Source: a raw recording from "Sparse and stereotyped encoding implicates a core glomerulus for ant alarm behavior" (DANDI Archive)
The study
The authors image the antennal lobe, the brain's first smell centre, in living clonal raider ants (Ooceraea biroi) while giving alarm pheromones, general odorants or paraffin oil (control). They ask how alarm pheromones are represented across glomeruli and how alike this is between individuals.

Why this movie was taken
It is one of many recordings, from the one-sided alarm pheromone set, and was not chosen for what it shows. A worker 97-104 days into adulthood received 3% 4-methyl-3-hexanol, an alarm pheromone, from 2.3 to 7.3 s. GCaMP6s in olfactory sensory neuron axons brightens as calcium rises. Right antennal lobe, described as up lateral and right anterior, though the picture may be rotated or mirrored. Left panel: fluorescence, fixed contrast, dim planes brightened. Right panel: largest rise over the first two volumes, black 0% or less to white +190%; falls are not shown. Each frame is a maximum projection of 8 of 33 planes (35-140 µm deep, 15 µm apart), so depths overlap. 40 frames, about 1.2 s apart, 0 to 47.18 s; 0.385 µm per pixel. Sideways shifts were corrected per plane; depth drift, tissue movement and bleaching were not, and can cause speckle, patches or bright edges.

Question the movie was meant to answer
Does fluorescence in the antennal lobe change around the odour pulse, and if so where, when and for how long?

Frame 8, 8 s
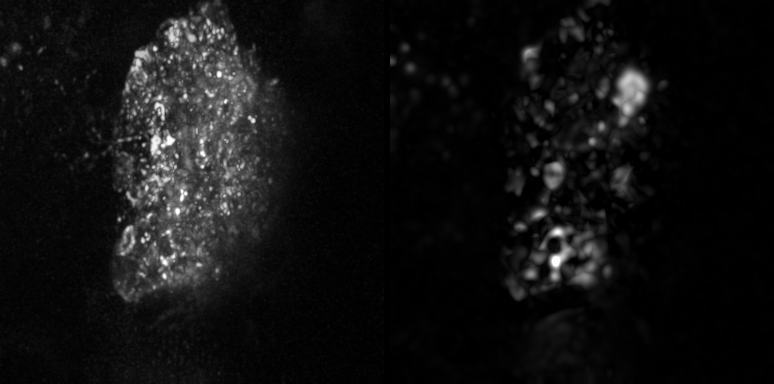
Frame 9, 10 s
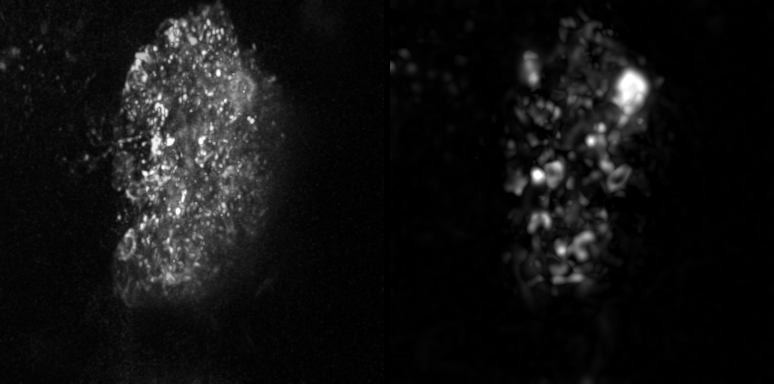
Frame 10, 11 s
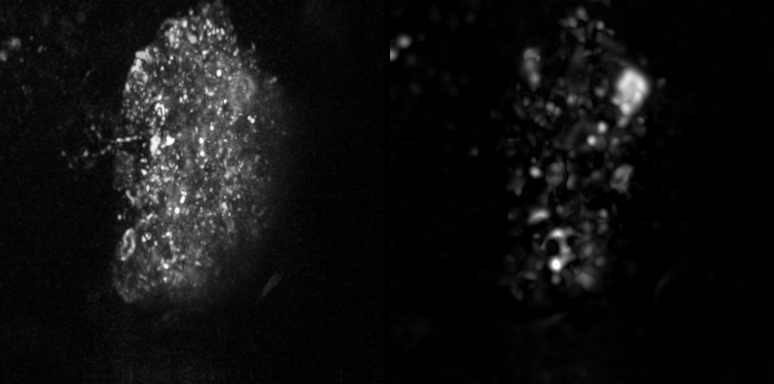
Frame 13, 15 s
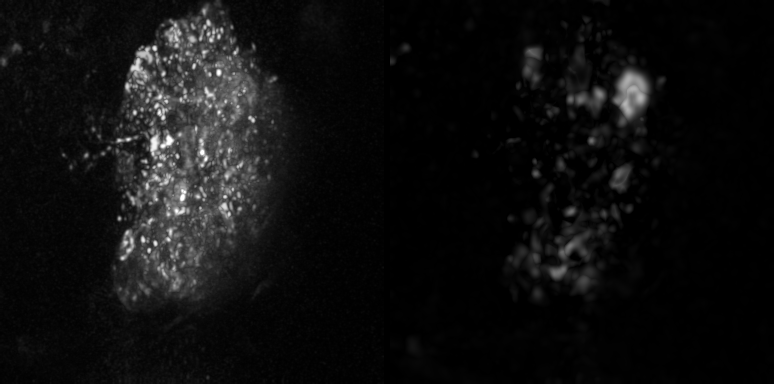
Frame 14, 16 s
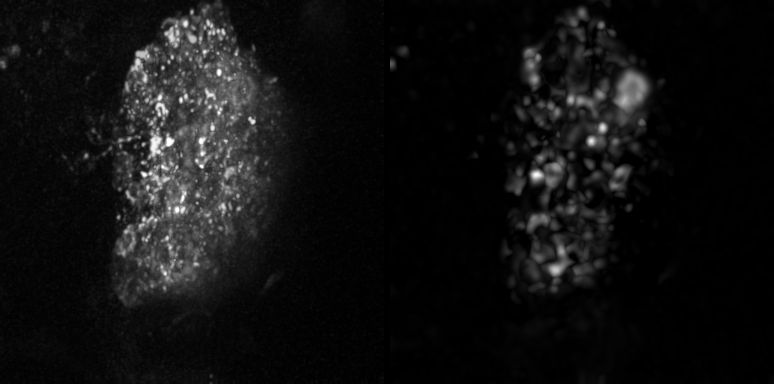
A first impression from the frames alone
The main pheromone patch may be two adjoining inputs: a medial tail lost by about 17 s and a round body that persists. Seen: at 7-15 s (frames 7-13) the patch is a rounded body with a medial extension; at 12 s the brightest part lies toward that extension. By 16-17 s the extension has almost gone and a nearly circular patch remains until after 30 s. Depth alone does not explain this easily: at 18 s the medial arch is partly back, as at 11-13 s, yet the tail stays absent. Established: axons sharing a receptor generally converge on one glomerulus, so differing kinetics suggest different glomeruli. Inference: a faster-recovering input sits beside a slower one. The notes treated the patch as one unit with a rim and a core.

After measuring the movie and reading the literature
Odour patch's fading tail may be tissue drift
In one recording of one ant, the brain spot that lit up for an alarm scent changed from pear-shaped to round, which tracks tissue drift better than it tracks time, so it does not show two separate inputs, although the data cannot rule them out.

Receptor neurons that share a receptor usually send their axons to one glomerulus, so two neighbouring spots that recover at different speeds could be two inputs. The first reader proposed this for a round patch and its medial tail in an ant given 4-methyl-3-hexanol.

The limits come first. The deciding tests, 3D registration of all 33 planes and a glomerulus boundary, cannot be run on this projection. The best replicate, the same ant's second trial, is inconclusive: its weak spur cannot be separated from the body's halo. The effect is therefore seen in 1 of 1 clear trial, and in 0 of 3 other movies with this odour.

What is seen: from 8.5 to 14.5 s the patch is pear-shaped; by about 17 s it is nearly round. 'Lost' is too strong. Of the evoked raw fluorescence, 29% remains in the tail and 52% in the body at frames 15-18. Whole-decay constants are 7.2 and 7.0 s with one pair of boxes, but 6.3 and 8.4 s with another, the latter favouring the reader.

What is inferred: tissue drift in depth. Texture around the masked patch predicts the tail/body ratio better than time does in 3 of 3 box choices (leave-one-out 0.55, 0.17, 0.30 against 0.11, -0.14, -0.08), and none of 32 circular shifts did as well. The body also dips while the tail is brightest, then brightens again from frame 14 to 16, long after the pulse. The reader's argument against depth was that 18 s resembles 11-13 s; the drift component is +6 against about -580. Two of two other ants show no matching medial tail.

Measurements against this reading: in the second trial texture does not predict the ratio, and time does slightly better. There the tail box rises earlier than the body at frame 7, 0.65 against 0.16 of the early response; plane timing, drift or a second input could each do that. In the main trial the drift component also trends with time and only 16 frames were fitted.

Taking a maximum over 8 planes 15 µm apart could itself produce the change, since a small depth shift swaps which part of a glomerulus is shown. I put one drifting glomerulus at about 60%, two glomeruli with different kinetics at 17%, and two with shared kinetics at 15%. The reason given for two inputs is not supported, but two inputs are not excluded.

The source paper could not be opened. The nearest paper opened, PMC11265976, studies whole alarm glomeruli and excludes some motion trials from one analysis; the passages read report no such tail. Differing time courses among ant glomeruli are already known.

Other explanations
Two adjoining glomeruli with different kinetics (about 17%). For: tail keeps 29% and body 52% at frames 15-18; tau 6.3 against 8.4 s in one of two box pairs; earlier rise of the tail box in the second trial, though planes within a volume are scanned at different times. Against: equal tau with the other box pair; drift predicts the ratio better than time in the main trial; no matching tail in 2 other ants.
Two glomeruli with shared kinetics, one drifting out of the sampled planes (about 15%). For: ring-like outlines lie at different heights in frames 9-10 and 11. Against: half-maximum area 454 px in this trial, against 445 (second trial), 424 and 433 px (two other ants). The main peak is weaker, so background may enter that area.
Axon bundle or heterogeneity within one glomerulus (about 8%): not separated from the favoured account by any test here.

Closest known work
Nearest: PMC11265976 (opened, passages). Same species, indicator and method, with alarm-responsive glomeruli including PGb and PGa; PGb responses to 3-hexanone decline more slowly in old ants. Differs: compares ages and whole glomeruli, not two parts of one patch. Left as new: only an unproven tail/body difference in one trial.
PMC2841603 (opened, passages): ant Camponotus fellah; glomerular time courses vary from phasic to tonic. Same: recovery differs between ant glomeruli. Differs: projection neurons, other odours.
PMC8270923 (opened, passages): Xenopus receptor axons; at least two axon subgroups in one glomerulus. Same: heterogeneity inside a patch. Differs: animal and stimulus.
PMC7318612 and PMC9518861 (not opened, abstracts): axial or other motion gives false signals in calcium imaging; same kind of artefact, other preparations.

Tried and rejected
Withdrawn from my first draft: 'in the second trial the tail outlasts the body (16.6 against 12.4 s)' and 'they fluctuate together (r=0.80)'. A box at the same height without a spur reads nearly as high (63 against 78% at frame 11), so that tail box is mostly the body's halo; after subtraction only 3-32% remains from frame 7 to 26 and the decay fit fails. Also withdrawn: spur reappearance at frame 10 of the second trial; it is visible in the map, but the box minus flank is lowest there (3%).
Right-panel tail box alone: contaminated by the diffuse band. Texture-matched difference maps: too noisy to time the tail. Half-patch fits in two other ants: most did not converge. Other-odour movies: patch absent in sampled frames.

